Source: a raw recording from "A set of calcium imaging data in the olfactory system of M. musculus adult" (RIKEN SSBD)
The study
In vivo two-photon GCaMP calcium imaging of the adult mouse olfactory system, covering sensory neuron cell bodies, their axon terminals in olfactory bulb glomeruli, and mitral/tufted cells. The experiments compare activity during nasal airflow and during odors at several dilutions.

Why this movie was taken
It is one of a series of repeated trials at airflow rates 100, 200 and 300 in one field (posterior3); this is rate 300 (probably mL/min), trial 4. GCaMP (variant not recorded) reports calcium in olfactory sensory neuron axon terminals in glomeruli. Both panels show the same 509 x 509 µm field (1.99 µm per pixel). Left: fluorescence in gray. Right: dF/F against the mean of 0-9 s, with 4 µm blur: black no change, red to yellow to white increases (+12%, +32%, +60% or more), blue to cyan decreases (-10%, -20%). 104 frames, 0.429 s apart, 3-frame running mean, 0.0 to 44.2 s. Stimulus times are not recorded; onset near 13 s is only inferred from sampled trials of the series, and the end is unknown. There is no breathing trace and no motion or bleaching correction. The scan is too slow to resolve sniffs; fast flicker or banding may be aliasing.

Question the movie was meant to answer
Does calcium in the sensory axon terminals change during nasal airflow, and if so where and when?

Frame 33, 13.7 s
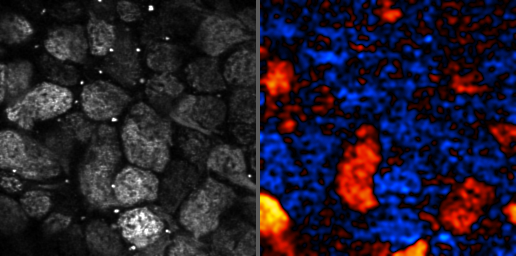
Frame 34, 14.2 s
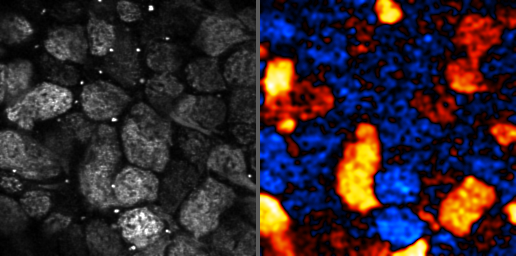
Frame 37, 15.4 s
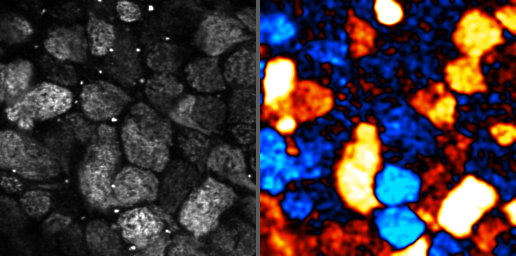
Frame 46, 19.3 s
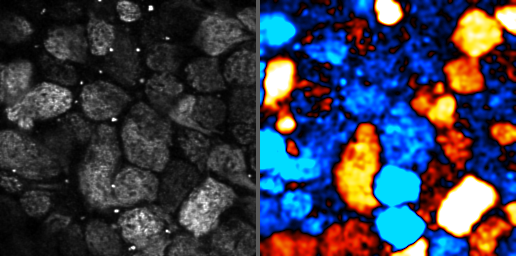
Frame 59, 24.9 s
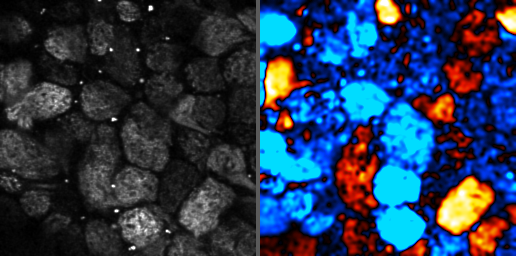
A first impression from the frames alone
Deep, sustained presynaptic calcium loss in glomeruli that were bright at rest. Seen: dips fill the outlines by 14.2 s, reach the -20% display limit in the central pair by 17.2 s, last through the inferred flow and partly reverse afterward. Tissue between glomeruli falls only a few percent. Established: the terminal signal falls if sensory spiking drops or if GABA-B/D2 receptors reduce calcium entry. Inference: these receptor channels may fire tonically and be turned down by flow, for example by inverse-agonist trace odor, removal of an ambient ligand, or a pressure effect that lowers cAMP. According to the trial comparison in the summary, the central pair is still suppressed at rate 100, where rises are weaker. That hints that suppression does not simply scale with excitation, but rests on one trial.

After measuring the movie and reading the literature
Nasal airflow dims some smell-nerve glomeruli, repeatably
When air is blown through a mouse's nose, calcium signal in the smell-nerve endings of five selected glomeruli fell in all six recordings checked (one field), while some neighbours brightened; why it falls was not tested.

Olfactory sensory neurons fire at rest, and calcium in their terminals reports it. Can nasal airflow lower that signal in chosen glomeruli? The tests that would show how, meaning cell-body imaging, receptor block, filtered air and a calcium-insensitive channel, cannot be run on these movies. So the dip is established here and its cause is not.

Five chosen glomeruli fell in all six movies, 30 of 30 cases, by 13-38% at 15-22 s, against at most 2.8% in any pre-stimulus window of equal length. In the main movie minima reach -41%, -40%, -35%, -57% and -29%, roughly twice the -20% display limit for most, while two neighbours rise by 56% and 125%. The dips start with or just after excitation, deepen to about 23-24 s and refill partly.

Processing is unlikely to have made them. The depths come from the gray panel, not the dF/F colours. The running mean can blur onsets by a frame or two but cannot create a 10 s loss, and clipping and gap signal do not matter. The unknown detector offset can rescale depth, not its sign. Drift is under half a pixel. Simulated defocus is too weak for the large glomeruli but not for the small left one, and 3 of 12 puncta dimmed by 25-46%. A focus or blood-volume contribution therefore remains possible.

'Bright at rest' is only partly right: the third-brightest glomerulus does not dip consistently, and brightness does not significantly predict change over 31 ROIs. Gaps brighten very slightly instead of falling.

Rate points two ways. The round glomerulus loses 34-38% at all rates although the rectangular riser shrinks to 12.5% at 100, which favours loss of ongoing sensory drive. The brightest glomerulus deepens with rate (rho -0.93), which fits inhibition following total excitation equally well. Six trials, one at the lowest rate, cannot settle it. I put peripheral loss of spiking at about 55% and presynaptic inhibition at about 28%.

The source paper was not readable; the file name ties the trials to its Figure 1D. The nearest paper I opened reports inhibitory odor responses in sensory terminals. What is left as new is sustained loss during airflow with no recorded odor, differing in its rate dependence between glomeruli, in one field of one mouse as far as I know. Two likely closer papers were closed to me, so this may already be published. Deciding test: image matching sensory cell bodies under filtered, humidified air, with and without GABA-B/D2 block.

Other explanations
1. Presynaptic inhibition (GABA-B, D2) driven by other glomeruli (about 28%). For: depth follows rate in the brightest glomerulus and tends to in the corner; onset is not earlier than excitation. Against: rate-independent round glomerulus; no distance effect; earlier work, cited by title in a check, found intra- but not interglomerular presynaptic inhibition. A global or saturating form remains possible. Not tested with drugs.

2. Adaptation or depolarisation block after a first excitation (about 8%). For: the third-brightest glomerulus rises early and then falls back, and glomerulus (y103, x96) dips late at 300. Against: early rises in the round and brightest glomeruli are at most 3.5% and 1.3% in 6 of 6 movies.

3. Focus, motion, bleaching or blood absorption (about 7%). Against: opposite signs in touching glomeruli, small drift, recovery after flow, losses too large for simulated blur in the large dippers. Not closed: no calcium-insensitive channel, blur is only a crude model of a focus shift, and three puncta dimmed by 25-46%.

4. Indicator pH change (about 2%): not testable here.

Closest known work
Nearest opened: PMC7335155 (Zak et al. 2020). Same: in vivo GCaMP3 in sensory terminals; says inhibitory responses were more easily detected in glomeruli than in cell bodies and considers GABA-B/D2. Differs: odors and mixtures, not flow alone. Left as new against it: sustained decreases during flow without a recorded odor, and their different dependence on rate.

PMC13116878 (2026; opened). Same: glomerulus-specific basal activity partly kept by endogenous and airflow-driven sensory spiking; notes it allows graded decreases. Differs: nostril plugging lowers activity; Twitch-2B in bulb networks.

PMC6597857 (2019; opened). Same: suppression linked to clean-air inhalation. Differs: tufted (21 of 231) and mitral (2 of 89) cells.

PMC7378796 (2020; opened): sensory-terminal sniff-locking without odor; no sustained loss in the passages read.

PMC8578712 (opened): mitral/tufted suppression persists under GABA-B block; different cells.

PMC3578271 (opened): odor-inhibited, tonically active juxtaglomerular cells.

PMC5676773 (not opened): odors inhibit fly sensory neurons by lowering constitutive receptor activity.

Inagaki et al. 2020, 'Widespread inhibition, antagonism, and synergy in mouse olfactory sensory neurons in vivo': seen only as a reference, perhaps closest; could remove the novelty.

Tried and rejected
- Lateral-shift and defocus artefact: too small for the large dippers; not excluded by blur simulation for the small left glomerulus.
- Clipping, gap signal, a few pixels dominating: none accounts for the dips.
- 'All bright glomeruli dip': rejected.
- Inhibition scaling with nearby excitation: no distance effect, but one field and weak power.
- Competition between excitation and suppression in (y103, x96), proposed in my first version: dropped, early rises do not grow with rate.
- 'Slower than sensor decay': weakened. The round glomerulus reaches half its fall about 1.5-2.5 s after onset; the rectangular riser halves about 0.5-1.3 s after flow end, and both ends are blurred by the running mean.
- Exponential fits failed for the late-dipping glomerulus at 300.
- In checks fixed boxes are about 4 px off in 300_1 and 200_4; checks correct this.
- A weaker glomerulus at (y44, x66) fell in 4 of 6 movies and did not repeat.

